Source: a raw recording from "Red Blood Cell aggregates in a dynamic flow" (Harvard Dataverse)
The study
Human red blood cells in their own plasma flow through a microchannel, where a second fluid stream entrains and shears the blood layer. The authors detect aggregates automatically and label them by size.

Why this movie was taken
It is one of 30 recordings, one per condition, covering two samples (#6 at 23 °C, #11 at 37 °C), three hematocrits and five flow rates. This one is sample #6, 15% hematocrit, 23 °C, 10 µL/hr, listed shear rate 8.2/s. Transmitted light, 20X, cropped to the blood layer; entraining fluid above, wall below and right-to-left flow are inferred. Only the processed video exists. Tint is not a stain or an identity: it codes detected size in each frame (blue small, green medium, red large; order inferred, limits unknown). Black circles appear to mark centroids. Touching or overlapping cells can be tinted as one object, so a colour change need not mean binding or break-up. 60 frames, 0.125 s apart as listed (subsampled from 160 frames/s), 0 to 7.4 s; about 0.54 µm/pixel (inferred). Time since flow onset is unknown; no stimulus is recorded. Motionless specks are probably dirt.

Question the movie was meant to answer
What sizes of red cell aggregate are detected at this hematocrit and flow rate, and how do they vary over time and across the layer?

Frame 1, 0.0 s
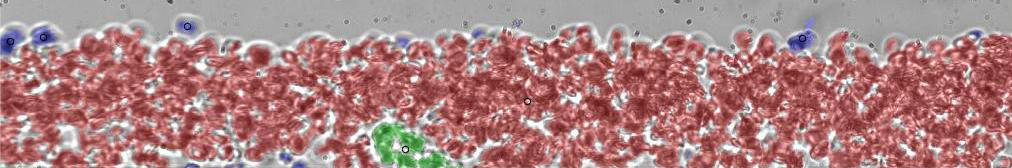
Human red cells are flowing in their own plasma as a layer roughly 70 µm thick, between the channel wall and a second stream that drags the layer along. From other work, plasma proteins, chiefly fibrinogen, draw these flexible, nucleus-free discs together into reversible stacks and clumps, either by bridging membranes or by depletion forces. Shear pulls them apart again, which is why blood thins as it flows faster. The experiment asks what aggregate sizes persist at a low listed shear rate of 8.2/s.

At this moment the layer is crowded and probably strongly aggregated. Nearly all of it is detected as one large object with a single centroid, threaded by small, irregular plasma gaps. That connected mass need not be one bonded aggregate, because cells overlapping through the channel depth would merge in projection even at 15% hematocrit. Near the wall, a medium-sized cluster about 40 µm across is bordered by plasma and encloses a pocket of it, which makes it a better candidate for a discrete aggregate. Along the entrained edge, rounded cells bulge individually, and a few register as small objects, probably single cells or small groups at the layer's margin. One frame cannot show whether any are binding or detaching.

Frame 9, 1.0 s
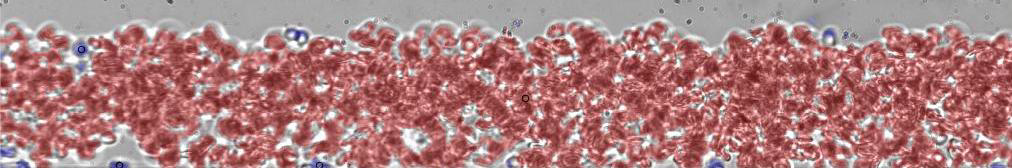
The red cells are being carried downstream as a crowded layer, so most of the change here is new cells replacing those that leave. A single cell standing clear at the entrained margin travels about 80 µm in 0.5 s (roughly 160 µm/s) in nearly equal steps, which supports the inferred flow direction. It lags the layer it rides on: the packed cells of the outer half are carried at about 260 µm/s, and those nearest the wall at about 90 µm/s. Mean shear across the layer is therefore only 2 to 3/s, below the listed 8.2/s, though the time and length scales are uncertain. Such gentle shear would favour aggregates persisting.

The connected mass spans the layer throughout, while its plasma gaps are rearranged. The medium cluster lost its separate detection within 0.125 s, probably by touching or overlapping neighbours in projection, and another medium group at the wall was counted for a single frame at about 0.25 s; neither binding nor break-up is shown. A motionless speck at the margin also alternates between size classes, confirming how fragile these labels are. Small groups keep appearing near plasma pockets at the wall.

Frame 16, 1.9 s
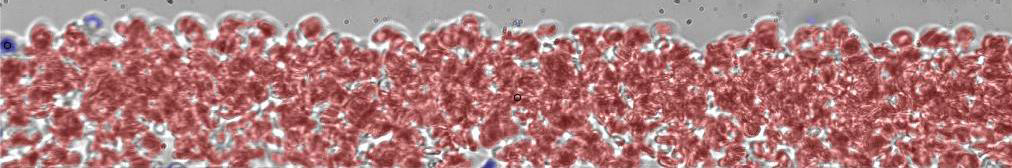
The red cells slide past one another in sheared strata as the layer moves downstream. Cells within a few micrometres of the wall advance about 11 µm per 0.125 s (roughly 90 µm/s), a small group in a plasma pocket some 10 µm in about 15 µm (120 µm/s), and cells at mid-layer about 32 µm (260 µm/s). The wall cells are therefore not still, and local shear near the wall is around 4/s, easing outward, still below the listed value. A touching pair at the entrained margin covers about 34 µm in one step (roughly 270 µm/s), so it travels with the layer beneath it.

The pair appears to stay together over that step, but this doesn't establish adhesion. Medium groups appear briefly at the margin and beside the wall, then rejoin the large detection within a frame or so, so neither assembly nor break-up is shown. The layer stays connected in projection, with plasma gaps more open toward the wall, where steeper shear may keep packing looser. Its margin has meanwhile moved outward by about 4 µm since the start, so the layer is slowly widening.

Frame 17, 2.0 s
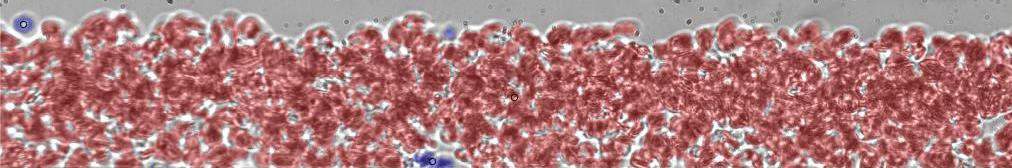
The red cells keep moving downstream in sheared strata, and over this single step nothing shows them joining or parting. A rounded cell at the entrained margin, already standing off the layer, is probably the one now nearer the downstream end and marked as a small object. If so, it covered about 38 µm (roughly 300 µm/s), slightly faster than the margin pair seen before. With cells at the wall near 90 µm/s, mean shear would be about 3/s, concentrated near the wall.

There, a small group again sits in a plasma pocket, but it lies about 30 µm downstream of the previous small detection. That is too far for the slow wall speed, so it is probably a different group newly resolved by the plasma around it. Another broad pocket is entering upstream. No medium objects are detected now, and the rest of the layer remains one projected mass, so the size classes still report crowding as much as adhesion.

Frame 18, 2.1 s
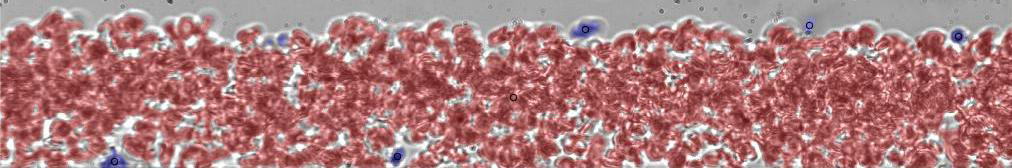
The outermost red cells are being dragged downstream almost as a coherent raft. Several bulges and notches along the entrained margin keep their order and spacing while advancing about 30 µm, or roughly 240 µm/s. Because this uses many cells, it is probably a better margin speed than the 300 µm/s I took from one uncertain match. Moving together could reflect adhesion, but neighbours at the same speed would also keep their places.

A protruding margin cell or pair, joined to the large detection before, is probably the elongated small object now edged by plasma. That looks more like a marginal gap being resolved than cells detaching.

At the wall, the leading part of the pocketed small group probably moved about 15 µm (roughly 120 µm/s) and now stands more upright, perhaps by rotating. Its former neighbour is no longer counted with it, so the smaller outline need not mean that cells came apart. A second small wall group is newly resolved downstream; the layer otherwise stays connected in projection.

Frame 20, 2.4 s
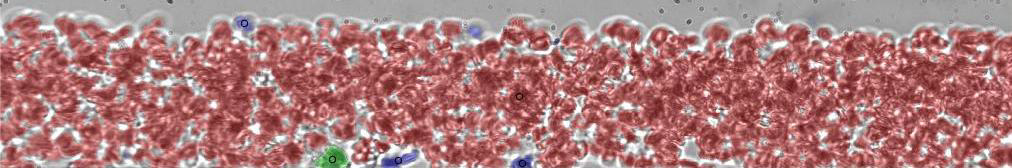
A slow-moving group of red cells by the wall is now resolved as a medium-sized candidate aggregate. About 18 µm across and edged by plasma, it keeps its separate detection over at least two successive frames, but its outline becomes rounder and it loses a small trailing lobe. That could be rotation or rearrangement of the cells, or just a shifting detection boundary. The small pocketed group seen earlier probably lies inside this outline, but whether cells have bound is not shown.

The group advances about 11 µm per step (roughly 90 µm/s), whereas a bulge of margin cells keeps its shape for two steps at about 240 µm/s. This supports the raft-like margin speed and puts average shear near 2/s, with slow cells confined to the wall. Cells behind the group seem to travel faster, narrowing the intervening plasma. Such catching up could bring cells into contact, where adhesion could then act. Elsewhere the layer remains connected in projection.

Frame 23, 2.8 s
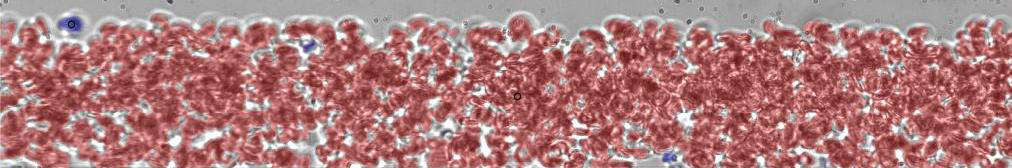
Shear is turning red cells over at the wall. A small elongated group, or perhaps a single cell seen edge-on, advances about 12 µm per step (roughly 100 µm/s). It swings from nearly parallel to the wall, through an oblique tilt, to nearly upright over 0.25 s. Its inner end swings downstream, as expected if cells farther from the wall move faster, so this is probably tumbling, and the rate fits a local shear of several per second. By the last frame it is no longer separately detected.

The medium candidate loses its separate label within the first step, probably as faster cells close the plasma around it. Contact or overlap could do this without adhesion.

One margin cell or small group holds about 250 µm/s for three steps, and a large plasma opening at mid-layer probably moves at just over 200 µm/s. The outer half therefore shears little, supporting shear concentrated near the wall, while the margin cell appears more clearly edged by fluid without any demonstrated detachment.

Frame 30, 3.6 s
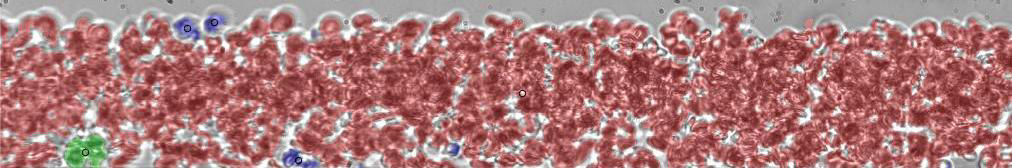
The red cells keep sliding in strata, but the flow is not steady: the layer is now about 9 µm wider than at the start, and cells at mid-layer have slowed from about 260 to 215 µm/s. Plasma pockets still briefly expose groups at the wall that faster cells then overrun. A ring-like cell there, almost clear of its neighbours, moves about 12 µm per step for two steps (roughly 90 µm/s). A plasma gap some 10–15 µm farther in probably moves at about 150 µm/s, and margin cells at about 210–250 µm/s. Local shear near the wall is thus around 4–5/s, easing outward.

A medium-sized candidate about 22 µm across, almost ringed by plasma at the wall, is counted for one frame at about 3.1 s. In the next frame two adjoining medium-sized groups appear near the downstream end, one just inside the other. The inner, faster one should then mostly leave the view, while the wall-side one touches its neighbours in projection, so neither loss of label shows binding. The rounded medium candidate now at the wall, also about 22 µm across, is a different group. Plasma surrounds much of it, but one frame cannot show whether its cells adhere. Most of the layer remains one detected mass.

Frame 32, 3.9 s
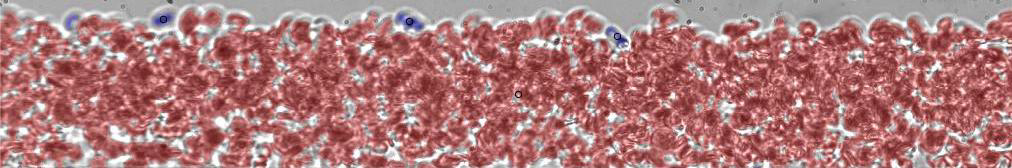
The red cells continue to slide steadily, but those standing farthest into the entraining fluid seem to lag behind. An elongated margin cell, or tight pair, advances about 24 µm per step (roughly 190 µm/s) with little change in tilt, as expected where local shear is weak. A rounded protruding cell probably covers only 14 µm per step, and another farther upstream about 18 µm, falling progressively behind a neighbouring clump. Their broader halos suggest a different focal depth, so they may lie nearer the channel's floor or roof, where flow is slower. This qualifies my raft-like picture of the margin: cells at different depths can slide past one another there too.

Such sliding could make cells overlap or separate in projection without adhesion. A medium margin group lasts only one frame, and the rounded wall candidate loses separate detection within a step. By contrast, a branched plasma gap about 20 µm from the wall stays recognisable for two steps at about 150 µm/s, so local packing there rearranges more slowly than the size labels change.

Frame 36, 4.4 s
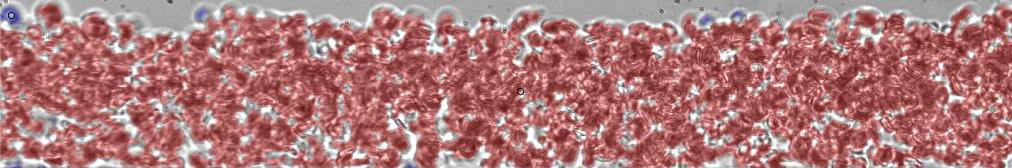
The red cells keep flowing steadily, and cells at the entrained margin now visibly slide past one another. A protruding cell with a broad halo advances about 18 µm per step for four steps (roughly 145 µm/s), while a clump just downstream covers about 25 µm, so their separation grows by some 30 µm. Sharper cells beneath appear to overtake the protruding cell and fill the notch ahead of it. This supports lagging cells at a slower depth, and the protruding cell's changing lean suggests it is rotating. Separation like this needs no broken bonds.

An adjacent small margin group keeps about 190 µm/s for three steps as its outline becomes squatter. Another rounded cell near the downstream end loses its small label while looking much the same, so contact in projection probably changed, not its binding.

By the wall, one small group probably moves at about 120 µm/s. A plasma gap at mid-layer probably moves near 210 µm/s while opening into branches, so shear remains concentrated toward the wall. No medium aggregate is detected, and most cells stay joined in projection.

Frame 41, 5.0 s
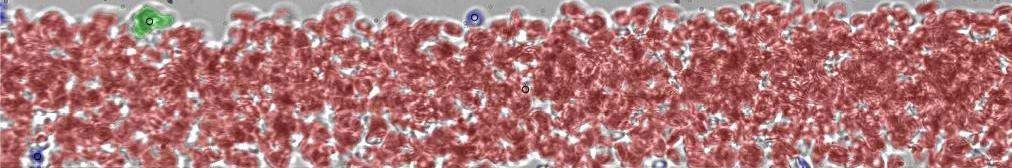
The red cells keep flowing in strata within a layer now some 13 µm wider than at the start, and one cell shows how contact in projection rewrites a size label. A rounded margin cell or small group advances about 24 µm per step (roughly 190 µm/s) for four steps; it is counted separately, absorbed into the large mass for one frame, then counted separately again, without changing pace. A real bond could hardly be inferred from such a reversal. The medium margin group at the end is probably the small object seen 0.25 s earlier, now counted with touching neighbours.

At the wall, a compact medium group is counted for one frame at about 4.6 s and is absorbed as it moves on at about 90 µm/s. An elongated one nearly 40 µm long then appears for one frame near the downstream end. Its inner end lies upstream, so shear should push its cells together as the inner ones catch up; this crowding could favour adhesion, but need not. Nearby upstream, a ring-like wall cell moves at about 90 µm/s, preserving the wall-to-margin speed difference. Cells look more tightly packed toward the upstream end, but this has been so since the start, so it may reflect uneven lighting or detection as much as cell density.

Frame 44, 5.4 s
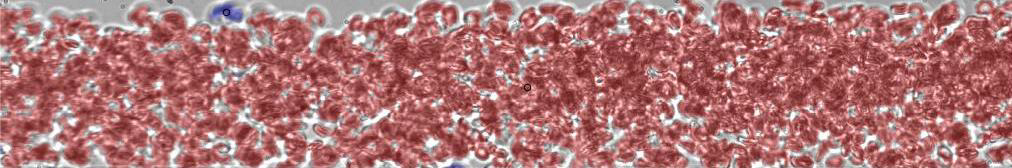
The red cells keep sliding in strata while the layer goes on widening, its entrained margin now nearing the edge of the view. Packing still looks tighter toward the upstream end, with fewer and narrower plasma gaps, but that difference keeps its place instead of travelling with the cells, so it is probably not a dense stretch passing through. Individual gaps are carried downstream as before.

Shear continues unchanged. A rounded margin cell or small group covers about 28 µm per step for three steps (roughly 230 µm/s), a branched plasma gap some 30 µm from the wall probably moves near 200 µm/s, and a small wall group about 80 µm/s. Velocity therefore still falls mostly near the wall.

The margin cell loses its small label in the last step while keeping its pace and round outline, and the earlier medium margin group is absorbed within one step. Neither shows binding. No medium object is detected afterward, so at this hematocrit crowding still hides any discrete aggregates.

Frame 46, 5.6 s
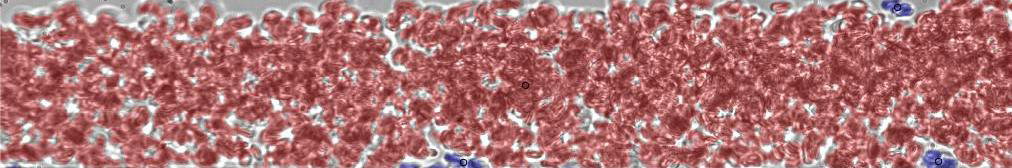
The red cells crowd the middle and outer layer, while plasma pockets persist by the wall, as they have throughout; the margin has now moved outward by about 16 µm. Known effects that lift deformable cells away from walls (PMC10374106) could contribute to the looser wall packing, but the movie doesn't test this. Within the outer layer, a branching plasma gap probably moves at about 200 µm/s and widens into a curved channel around one rounded cell, so local packing can loosen without demonstrating bond rupture.

Nearer the wall, another branched gap, about 30 µm in, holds roughly 175 µm/s for two steps, slightly below my last estimate at similar height. A protruding margin cell probably covers 27–29 µm per step (around 220 µm/s), changing from a ring to a slim oblique profile, as a disc turning toward edge-on would.

Several margin cells carry small labels for just one frame. Two small wall groups become clearly separate at the end as plasma outlines them, too late to test cohesion. No medium aggregate is detected.

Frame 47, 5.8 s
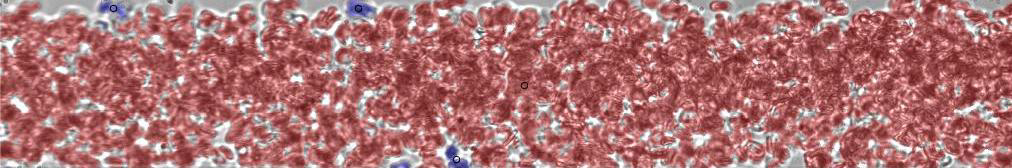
The red cells keep sliding in strata, and most of those hugging the wall still move at about 90 µm/s. One small flat group there seems slower: it stays separately counted and advances only about 4–5 µm (roughly 35–45 µm/s), if matched correctly, so a few cells in the last micrometres may lag the rest. The larger small group changes outline too much to match over this step. It becomes taller, with its inner end leaning downstream, as expected if shear is turning it or if faster cells from behind now overlap it. Keeping a label for one step is therefore weak evidence of cohesion.

Farther in, plasma gaps at mid-layer probably move about 27 µm (around 220 µm/s), and a slim margin cell about 30 µm (roughly 250 µm/s), so the outer half still shears little. The curved plasma channel has moved on downstream, and densely packed cells take its place. Different margin cells now carry the small labels, and no medium aggregate is detected.

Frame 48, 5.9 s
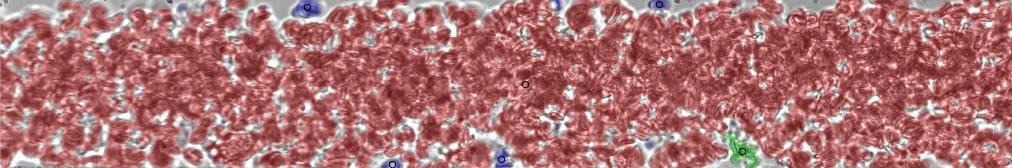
The red cells keep sliding in strata, with speed rising steadily away from the wall. Most cells at the wall move at about 90 µm/s, while the one small flat group keeps its label and probably lags at about 40–50 µm/s. A plasma gap about 27 µm in moves at roughly 150–185 µm/s. Local shear is thus around 3–4/s. Margin cells move at roughly 225–255 µm/s, so shear is gentler farther out.

The larger small group is no longer separately detected, perhaps because faster cells have closed over it. The newly labelled small group lies upstream and must be a different one. Also upstream, an irregular medium-sized candidate about 18 µm across appears at the wall, edged by plasma. It could be an adherent clump, or neighbours touching in projection. The slim margin cell gains a small label without a marked change in pace, again showing label changes without demonstrated detachment. Dense packing still joins most of the layer.

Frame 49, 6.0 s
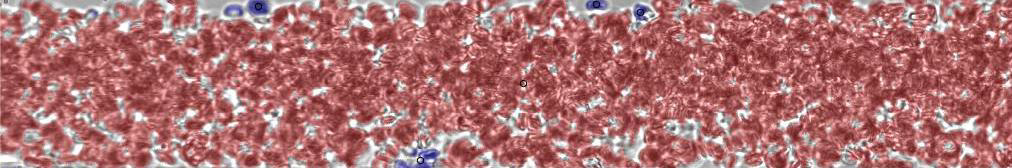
The red cells keep sliding in strata, and the wall clump that looked most like a discrete aggregate is no longer separately counted after one step. This 18 µm candidate was only partly edged by plasma, so faster inner cells probably closed the remaining gap and joined it to the large mass in projection; neither dispersal nor further binding is shown.

Both small wall groups also lose their labels. The irregular small group now at the wall lies too far from the upstream one to match any wall speed. It sits about where the larger group that lost its label one step earlier should have been carried, so plasma may simply have outlined that group again.

At the margin, a rounded cell or small group advances about 27 µm (roughly 215 µm/s) with little change in form, and a flatter one probably covers about 34 µm (275 µm/s). A plasma pocket some 20 µm from the wall probably moves at 110–130 µm/s while curving around a rounded cell, so speed still rises outward. Dense packing persists, and no medium aggregate is detected.

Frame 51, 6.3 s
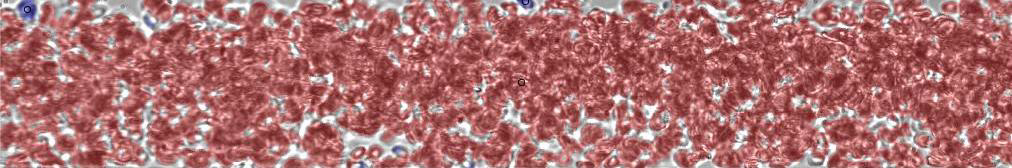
The red cells keep sliding in strata, and shear is probably rearranging the small group by the wall. It stays separately counted for one step, moving about 12 µm (roughly 100 µm/s) if matched correctly, but shrinks from an irregular cluster about 20 µm long to a compact one about half that. In the next step, the plasma pocket here contains a few small, ring-like or rounded cells that look individually outlined, more like loose neighbours than a tight stack. Some may have entered from behind, so break-up isn't shown.

The pocket's inner border advances faster, probably around 160 µm/s, as does a ring-like cell upstream some 12 µm from the wall. A notch in the entrained margin probably holds about 230 µm/s for two steps, so speed still falls mostly near the wall.

Branching plasma gaps stay in the wall-side half while the outer half stays densely packed. The margin itself has moved outward by about 20 µm since the start and now runs along the edge of the view, so any further widening would be cut off. No medium aggregate is detected.

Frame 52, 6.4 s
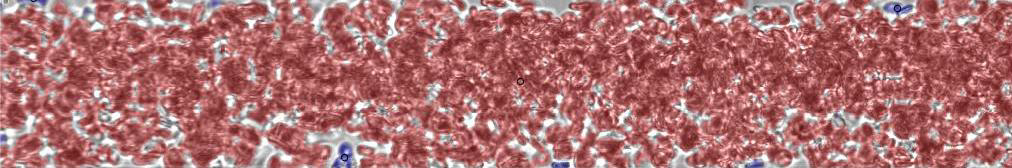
The red cells keep sliding in strata, and a group exposed in a plasma pocket at the wall is probably being turned or rearranged by shear. Two small objects lay in this pocket; now one stands upright there, about 12 µm tall. If it is the one nearest the wall, it advanced about 9 µm (roughly 70 µm/s) and was tilted up as its inner end was carried ahead. Alternatively, the inner object may have caught up and overlapped it, though that would need over 200 µm/s, too fast so near the wall. Neither reading shows binding.

At the entrained margin, two notches keep their shape while moving about 26 µm (roughly 210 µm/s). A bulge already present upstream keeps pace with them and becomes an elongated small object, so plasma probably resolved it without any change in adhesion.

The other small wall groups lie too far from earlier ones to match the slow wall flow, so they are probably newly outlined. Plasma gaps remain widest toward the wall, the middle and outer layer stay dense, and no medium aggregate is detected.

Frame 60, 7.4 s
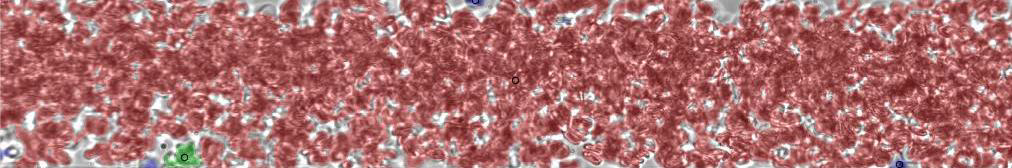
The red cells keep sliding in strata to the end of the recording, in a layer that has widened from about 70 µm to at least 90 µm and now reaches the edge of the view. The flow has also picked up again: a small margin group moves about 33 µm per step for two steps (roughly 260 µm/s), and mid-layer cells at about 250 µm/s, up from about 215. A plasma gap some 30 µm from the wall probably moves at 190 µm/s and wall cells at 95, so speed still falls mostly near the wall.

There, a medium-sized candidate about 17 µm across is resolved in a plasma pocket, with smaller objects just downstream. It was not counted one step earlier, but another medium object was counted at 7.1 s about where wall flow would bring this one from. It is probably the same group, absorbed in projection and then resolved again, so its label shows neither assembly nor break-up. Farther upstream, wall cells show nested outlines and parallel bands. These could be discs stacked face to face, as in rouleaux, but overlap or diffraction could look similar.

Over the movie, medium objects come and go, mostly at the wall or entrained margin, without a clear size trend. At this hematocrit, connectedness in projection dominates the detected sizes, and adhesion remains unproven.

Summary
Human red cells flow in plasma as a crowded layer pulled along by the entraining stream. Plasma proteins are known to draw such cells into reversible aggregates, while shear separates them. Throughout the movie, cells slid in strata: roughly 80–100 µm/s at the wall, 120–200 µm/s farther in and mostly 215–265 µm/s in the outer half, with cells protruding from the margin often lagging at 145–190 µm/s. Shear was therefore concentrated near the wall (about 4/s), where a small group or single cell probably tumbled (2.4–2.6 s). Mean shear, about 2–3/s, was below the listed 8.2/s.

Plasma pockets briefly exposed groups at the wall (for example 2.4, 3.1, 4.6, 5.9, 7.1 s), which faster cells then overran. The layer was not steady. Its margin moved outward all through the recording, by about 9 µm at 3.6 s and 20 µm at 6.3 s, widening the layer from about 70 to at least 90 µm, where the cropped view cuts it off. Mid-layer speed fell from about 260 to 215 µm/s by 3–5 s and recovered to about 250 µm/s by the end. No binding or bond rupture was demonstrated.

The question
The movie answers partly. At every moment, one large object spans nearly the whole layer (0.0–7.4 s), probably combining adhesion, contact and overlap through the depth. Medium objects, about 15–40 µm across, are counted in about a quarter of the frames, at the wall (0.0, 0.25, 1.5, 2.3–2.4, 3.1–3.3, 3.6, 4.6, 4.9, 5.9, 7.1, 7.4 s) or margin (1.1, 3.8, 5.0 s), and usually lose their labels within a step or two; some labels return without any change in the group's pace. Small objects, single cells or small groups, occur mainly at the margin and beside wall pockets. Neither smaller class shows a clear time trend, though late margin objects are partly cropped and the large object grew as the layer widened. Detected sizes thus vary across the layer chiefly with surrounding plasma; true aggregate sizes remain unresolved. The same group reported that separate aggregates were hard to distinguish at 15% hematocrit, and that overlap in depth could affect sizes (PMC6053157). In the 5% recording of this sample at higher flow, by contrast, isolated stacks and clusters are plain, so the blood does aggregate.

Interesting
1. The layer widened by about 20 µm while motionless specks kept their places, so camera drift is unlikely. The flow slowed and then recovered meanwhile. In two other 15% recordings the margin wanders both outward and inward by 6–7 µm, and syringe pumps are known to be unstable at low flow (PMC7281095), so a shifting balance between the streams is likely, though more cells may also have arrived. I am confident in the widening, not its cause. Longer recordings with monitored pump flow and cell counts would test this.

2. Plasma pockets persisted near the wall from start to end (about a quarter of the area within 10 µm of it) while the middle of the layer stayed densely packed (about 5% open). Cells may migrate away from the wall, or steep shear may loosen packing there. I am confident of the pattern, not the cause. Comparing normal with chemically stiffened cells, with and without aggregation, across flow rates could separate these explanations.

3. Wall cells showed nested outlines and parallel bands at 7.4 s, possibly face-to-face stacks surviving shear; overlap or diffraction could look similar. Banded stacks do occur in the dilute recording of this sample, which makes rouleaux plausible, but my confidence is low. Unprocessed confocal imaging of membrane-labelled cells, compared with a non-aggregating medium, would show whether discs stack and travel together.

